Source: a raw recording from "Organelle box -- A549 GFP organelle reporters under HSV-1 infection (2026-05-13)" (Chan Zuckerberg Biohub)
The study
Live A549 human lung adenocarcinoma cells, with one GFP-tagged organelle marker per well, were left uninfected or given mCherry-tagged herpes simplex virus 1 (HSV-1) at MOI 3 and imaged on a spinning-disk confocal.

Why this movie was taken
It is one of 16 infected fields with the MAP4 marker; 8 uninfected fields (well D2) are the control. The collection covers eight markers; nobody chose this field for what it shows, so it may be uneventful. Top left: GFP-MAP4 (microtubules), a maximum projection that may not span the cells' whole depth. Top right: label-free phase reconstructed from brightfield, one plane. Bottom left: the virus's mCherry, which fills infected cells, one plane. Bottom right: Hoechst (DNA), one plane. There are 8 frames, 3 h apart, at 0 to 21 h after virus was added; cells can move, divide or detach unseen between frames. Scale 0.352 µm per pixel. Fluorescence is reduced in size, with fixed contrast and gamma 0.7; the brightest parts can saturate. No correction for bleaching, drift or focus was added. Fields of one well may overlap and are not independent replicates.

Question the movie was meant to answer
Do the microtubule marker, cell shape, nuclear DNA stain and viral mCherry signal change over 21 h after virus is added, and if so when and in which cells?

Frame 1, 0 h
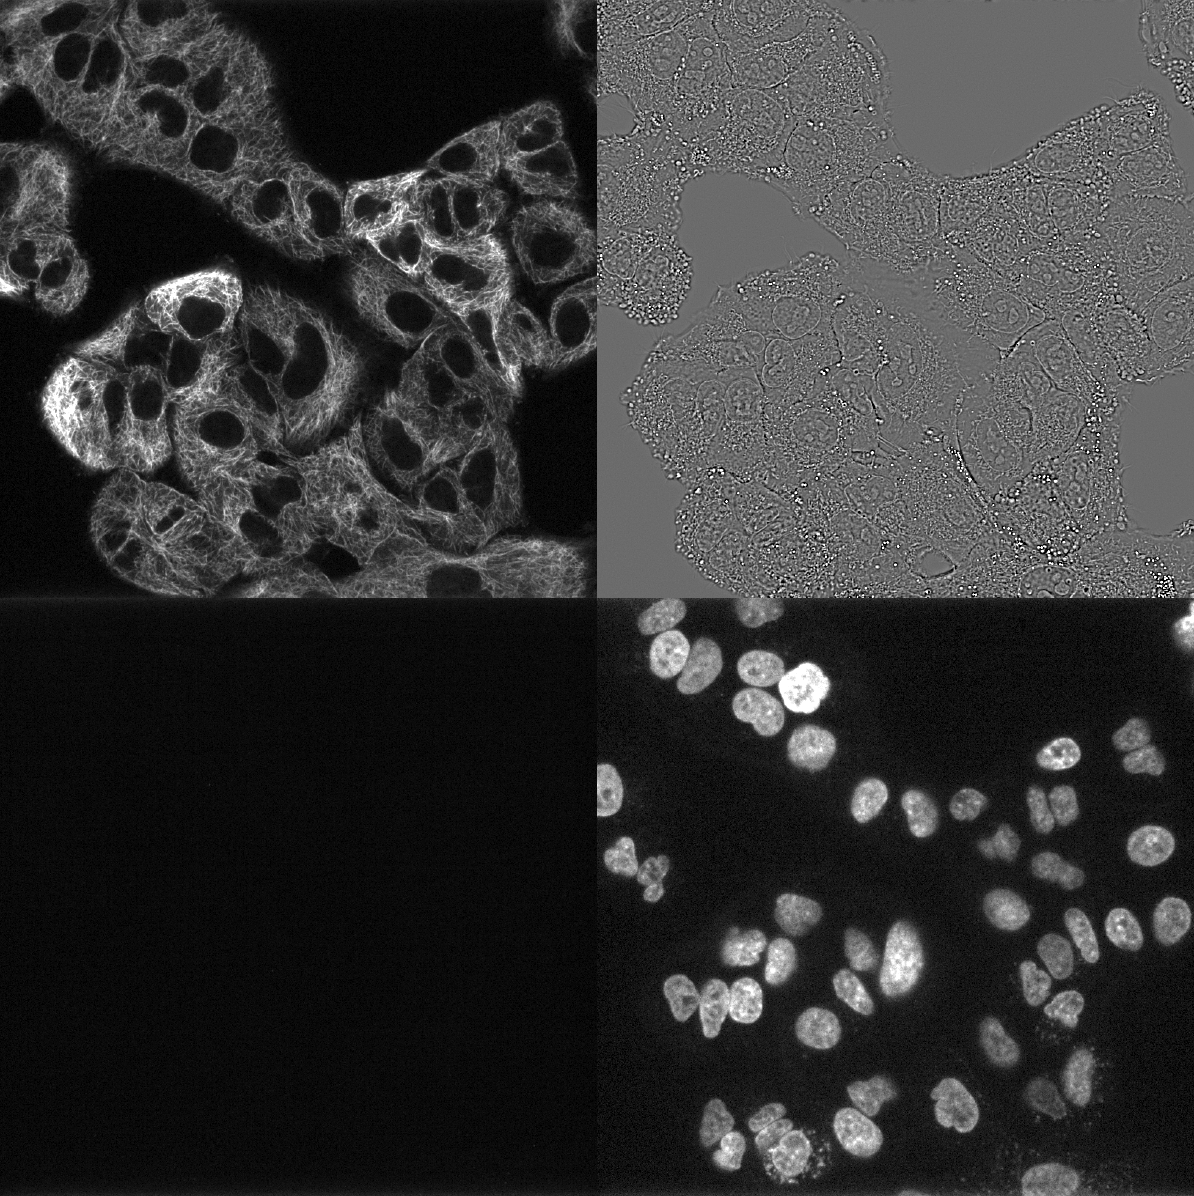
These A549 lung carcinoma cells grow as flat epithelial islands, each cell carrying an interphase microtubule network that positions organelles, supports cell shape and serves as track for dynein and kinesin motors. MAP4 binds along the microtubule lattice and stabilises it, so GFP-MAP4 reports both the layout of the polymer and where the protein itself is bound. HSV-1 exploits these tracks: in other work, incoming capsids ride dynein to the nucleus, where viral DNA is transcribed and replicated in compartments that push host chromatin aside. The experiment asks how the network, cell shape and chromatin change as viral genes come on.

At 0 h the cells still look uninfected. MAP4 decorates fine filaments that curve around the nuclei and reach the cell edges. Its level differs several-fold between neighbours, probably from uneven transgene expression, so later changes must be judged cell by cell. Cells remain spread and in contact, with phase-visible borders and granules. Hoechst fills oval nuclei with textured chromatin; some are lobed or clustered, and one is much brighter, so irregular nuclei predate any viral effect. A few cells also have Hoechst-positive specks around the nucleus, of unknown origin. No mCherry is detectable, as expected before viral gene expression; this does not show which cells have taken up virus.

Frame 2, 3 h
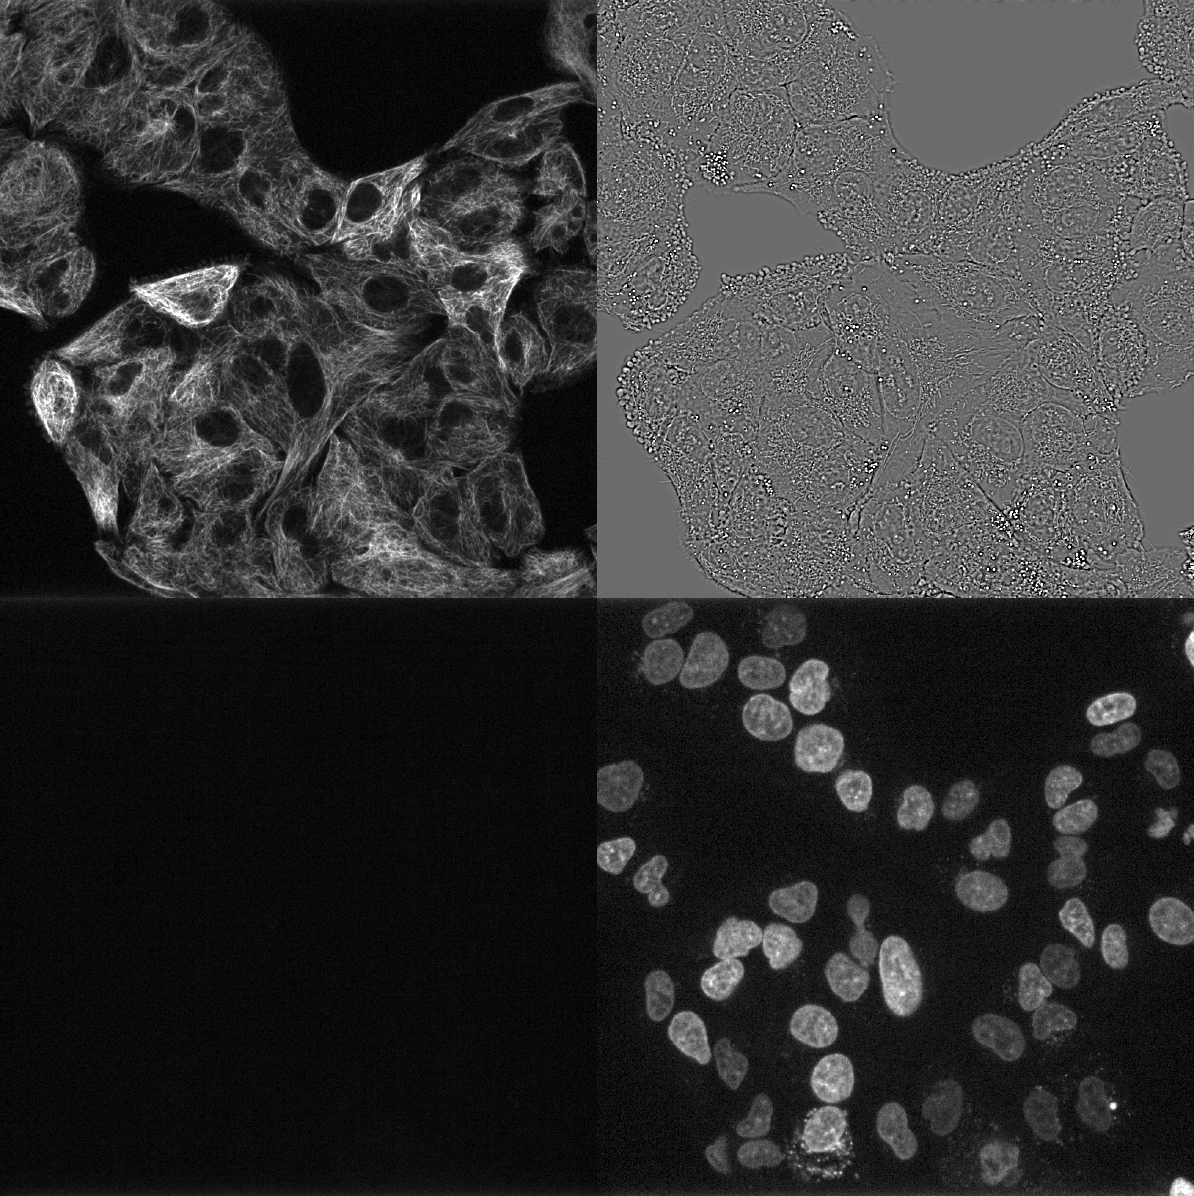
The epithelium is still spreading, with at most a trace of viral gene expression: a broad patch in the lower island is barely above the mCherry background, and every other cell is indistinguishable from it. In other HSV-1 work, an mCherry reporter typically switched on 100 to 300 min after infection began, with over 3 h of variation between cells [PMC5671993], so a nearly dark field is expected here; uptake cannot be judged.

Cells have shifted within the islands, which cover slightly more ground. Some edge cells with high MAP4 have become narrower and more angular, while central cells show long, aligned microtubule bundles, probably organised along the axis of spreading or tension. An upper-island cell has a radial array beside its nucleus, consistent with a centrosome. The polymer therefore persists. Filaments now also cross many nuclear areas, which could reflect flatter cells or a different projected depth.

Nuclei are dimmer with crisper edges. Hoechst falls by about 39%, against 4 to 22% in three uninfected fields, so dye loss alone is unlikely, though focus or a difference between wells could contribute. One central nucleus is now dumbbell-shaped, perhaps squeezed between neighbours. No chromatin margination is evident. Uninfected islands also spread over these 3 h, so the movements need no infection.

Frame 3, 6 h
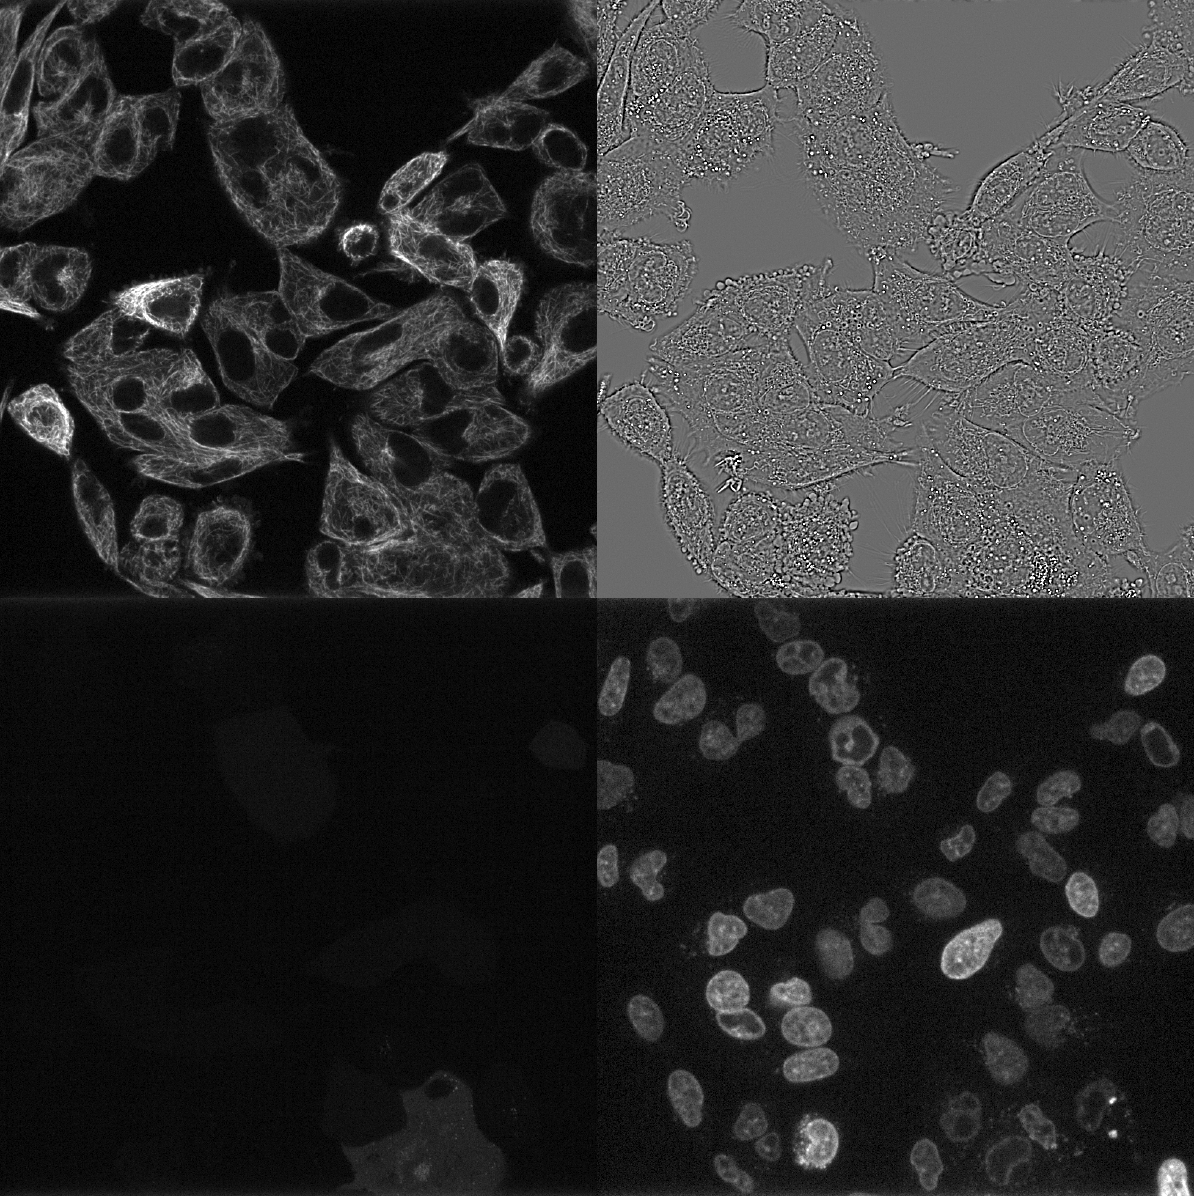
Productive infection has become visible in a minority of cells. Viral mCherry is strongest in a spread patch in the lower island, where a few bright puncta already stand out, and just detectable in a large upper-island cell, a cell at the far right and a few central cells. Several of these contain hollowed nuclei: Hoechst now outlines a rim around a dark interior, with a chromatin remnant in the upper-island nucleus. This fits viral replication compartments displacing host chromatin, although viral DNA was not labelled. A small rounded cell also has a rimmed nucleus but no detectable mCherry, so chromatin change may precede detectable reporter. The curved nuclei of the left-hand cluster are not evidence for this, because they were already lobed at 3 h.

The islands have also broken up. Cells have contracted, leaving gaps and thin retraction fibres, and the small rounded cell has a bright MAP4 ring. The MAP4-lit area falls from about 77 to 64% of the field, while in three uninfected fields it keeps growing. Ordinary motility therefore does not explain the retraction; because cells without detectable mCherry retract too, infection below the reporter's detection limit is probable, although a stress confined to this well cannot be excluded. Microtubules persist, now curving around the nuclei. Multiple nuclei share the larger mCherry-positive areas; fusion is possible, but overlap or pre-existing multinucleation is not excluded.

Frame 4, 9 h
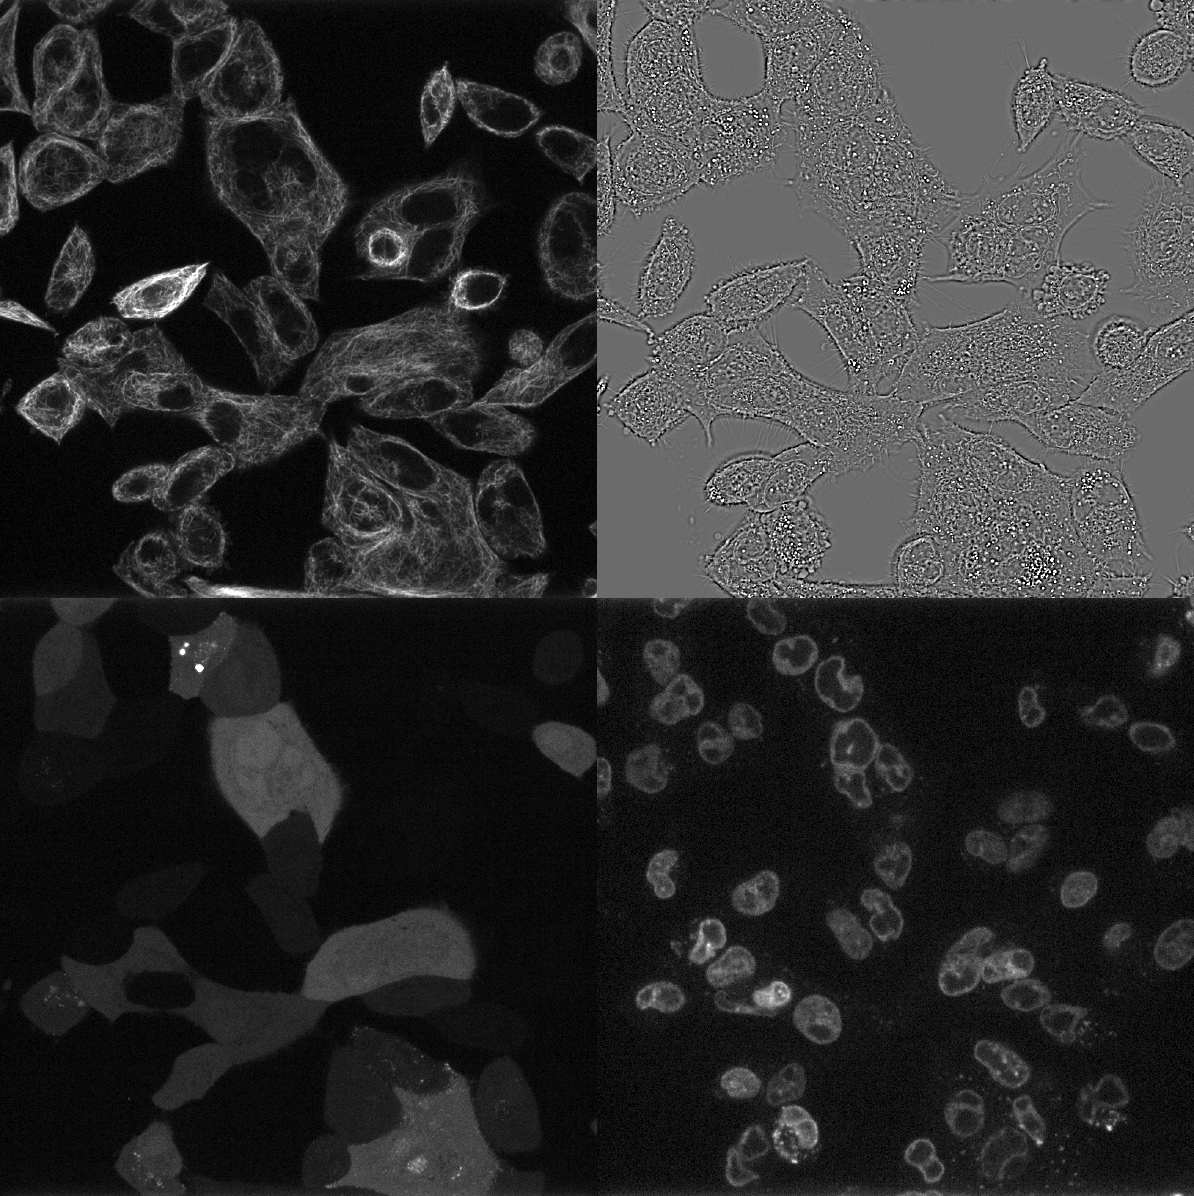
Viral gene expression has spread from a few cells to most of the field, and the early cells now express strongly. mCherry climbs steeply in the large upper-island cell and a central cell, matching the lower patch that led at 6 h. Neighbours differ several-fold across sharp borders, so those cells have not mixed cytoplasm. At MOI 3 this staggering probably reflects unequal viral dose and onset within the first round more than spread. A group right of centre remains mCherry-negative.

Chromatin reorganisation is now widespread: many nuclei have Hoechst rims, dark cavities or crescents, including in weakly mCherry-positive cells. This supports growing replication compartments, with nuclear change not simply tracking reporter level.

MAP4-decorated microtubules persist in strong expressers, bending around nuclei and following cell margins, so infection has not dismantled the network. The lower-left island has thinned into a bridge with isolated spindle-shaped or compact cells, suggesting weakened adhesion or altered contractility. Bright mCherry puncta in a few cells could be aggregates or degradative vesicles.

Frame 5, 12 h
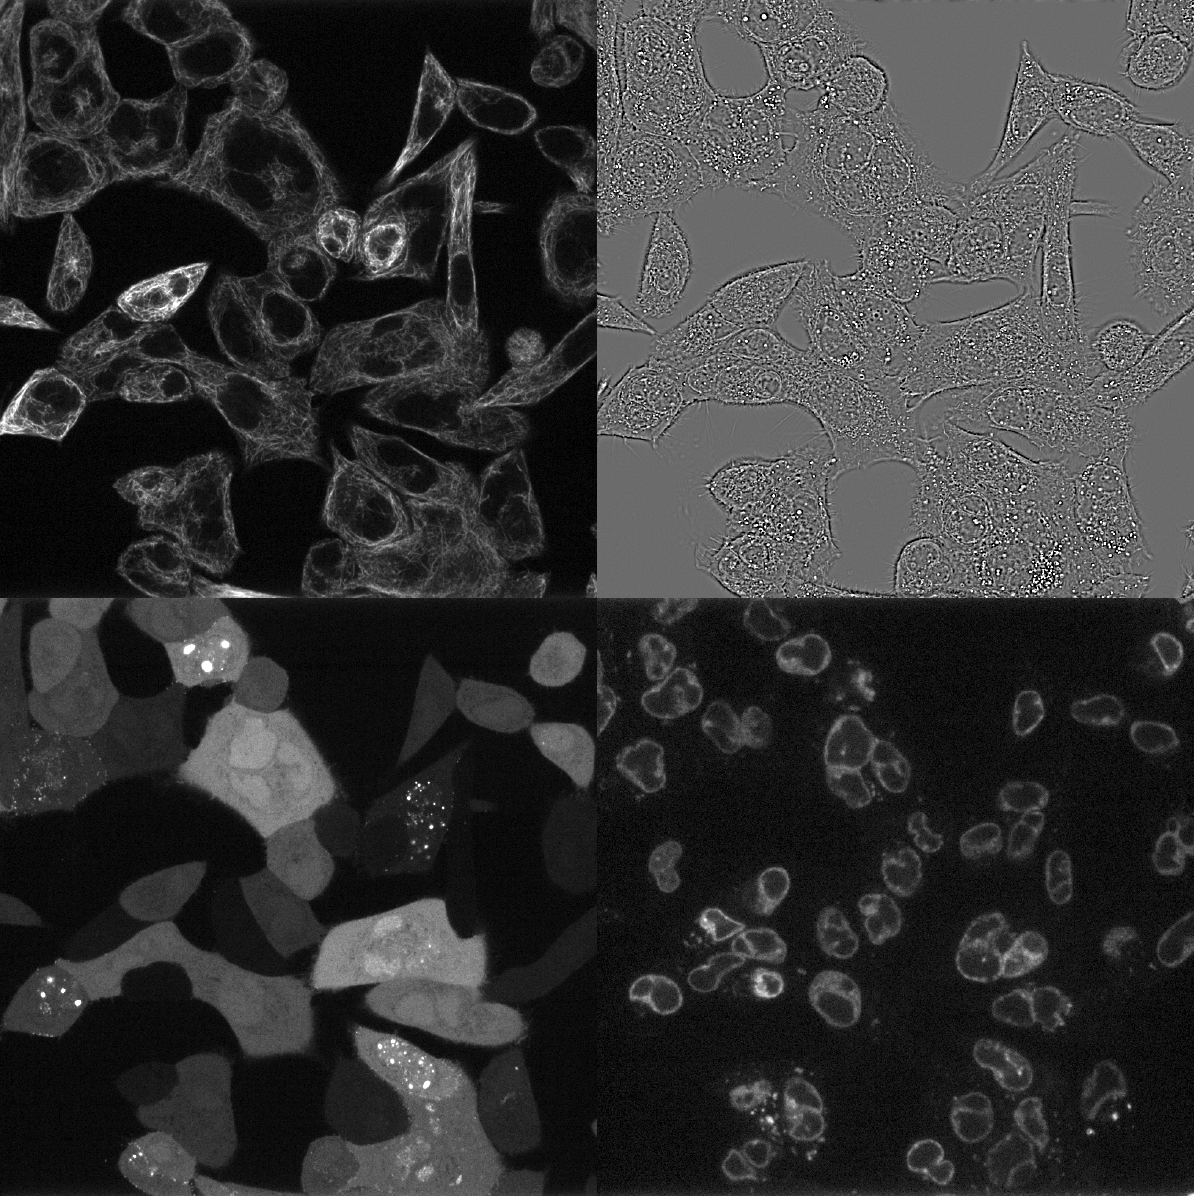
Viral gene expression has now reached nearly every cell, including the group right of centre that was mCherry-negative at 9 h, while the early cells keep brightening. Exceptions include a small cell enclosed by a curved neighbour in the lower-left island and a rounded cell at the right, both at or near background. In the strongest expressers, mCherry is brighter in the nuclei than the cytoplasm; free mCherry may enter through pores and fill nuclei enlarged by replication compartments. Bright puncta have grown or appeared in several cells, over or beside the nuclei, even where diffuse mCherry is weak, so they do not simply track expression. Aggregates, lysosomal deposits or nuclear inclusions remain possible.

Many more nuclei are now thin Hoechst rims, consistent with further chromatin displacement. One upper-island cell has contracted into a ball, its crescent nucleus becoming irregular clumps. It keeps a network of MAP4 filaments, whereas mitotic cells in the uninfected fields show a bright spindle and compact chromosome plates, so cytopathic rounding is likelier than mitosis.

MAP4 filaments persist, gathered more around nuclei and margins. Shape change is not uniform retraction: two right-hand cells have elongated along microtubule bundles, and compact lower-left cells have respread, so contraction is partly reversible.

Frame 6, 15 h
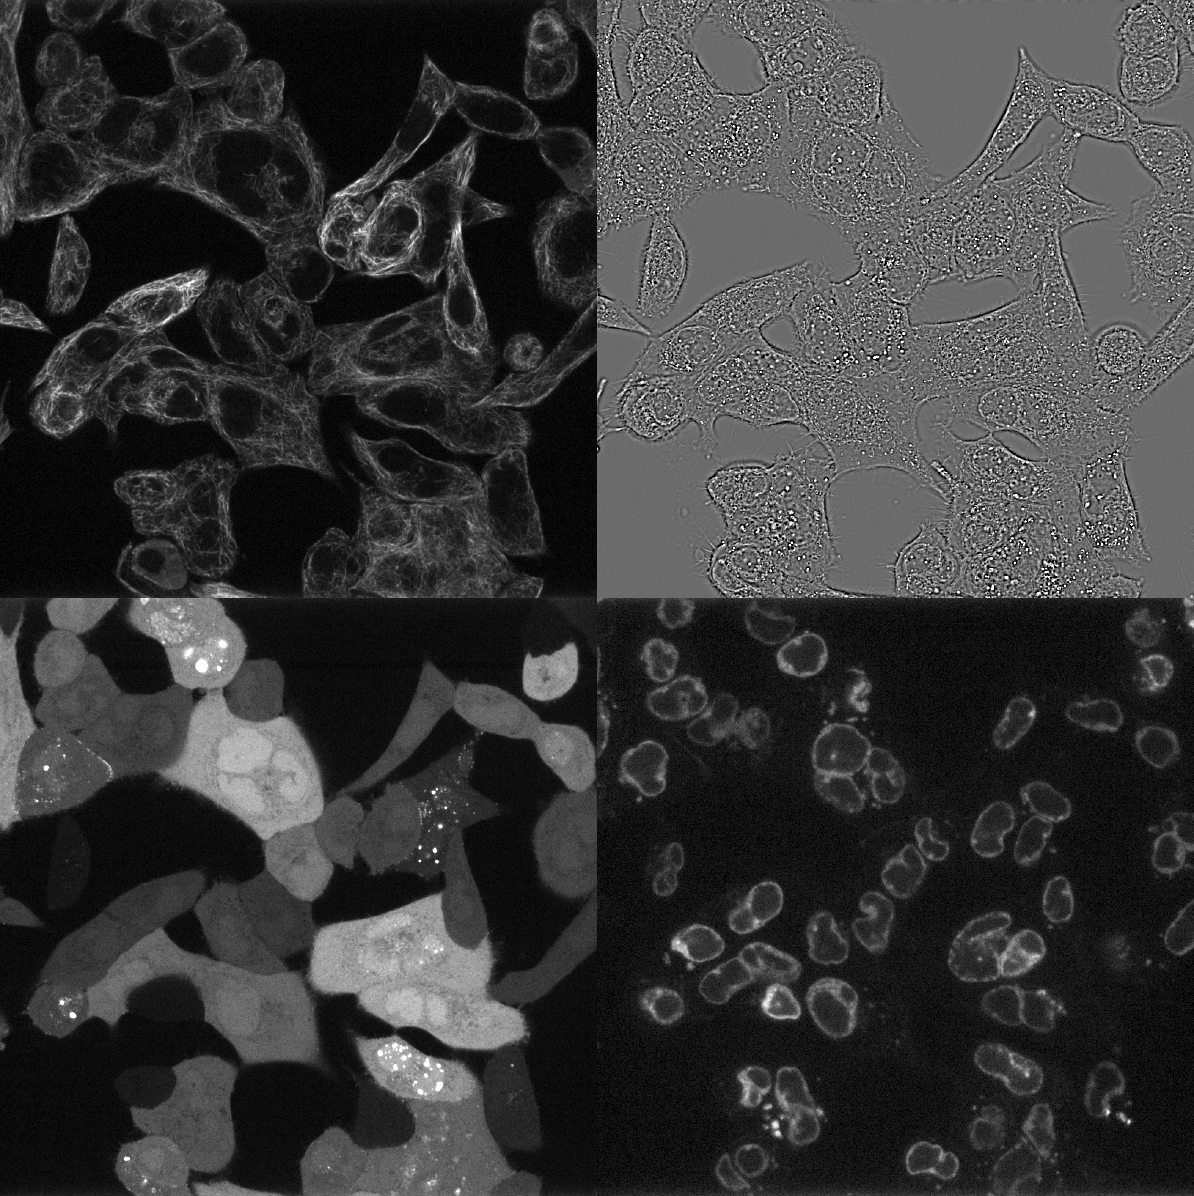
Viral protein keeps accumulating, but unevenly. mCherry climbs in the lower of the two adjoining central cells until it nearly matches its upper neighbour; fusion could equalise them, though a border remains and independent catch-up is simpler. A few cells stay very dim beside bright ones.

In the large upper-island cell, mCherry-rich nuclei with thin Hoechst rims are pressed together. MAP4 filaments form a branched cluster near the narrow clefts between them, probably because swollen nuclei confine the microtubules.

Puncta redistribute: a left-hand cell now has a beaded line along the margin facing its neighbour, and the punctate right-hand cell has spots reaching into a protrusion. Transport of viral material to contacts is possible, but these are not identified particles.

Two compact, MAP4-bright cells have respread with curved bundles, whereas in one punctate lower-left cell MAP4 turns from filaments into an even cytoplasmic haze, its fine contrast more than halving in 3 h. Local polymer loss or detachment of MAP4 would both do this; in other work HSV-1 ICP0 dismantled microtubule networks in Vero cells [PMC2882321]. The balled upper-island cell has partly respread with its filaments despite clumped Hoechst, so its rounding was not terminal.

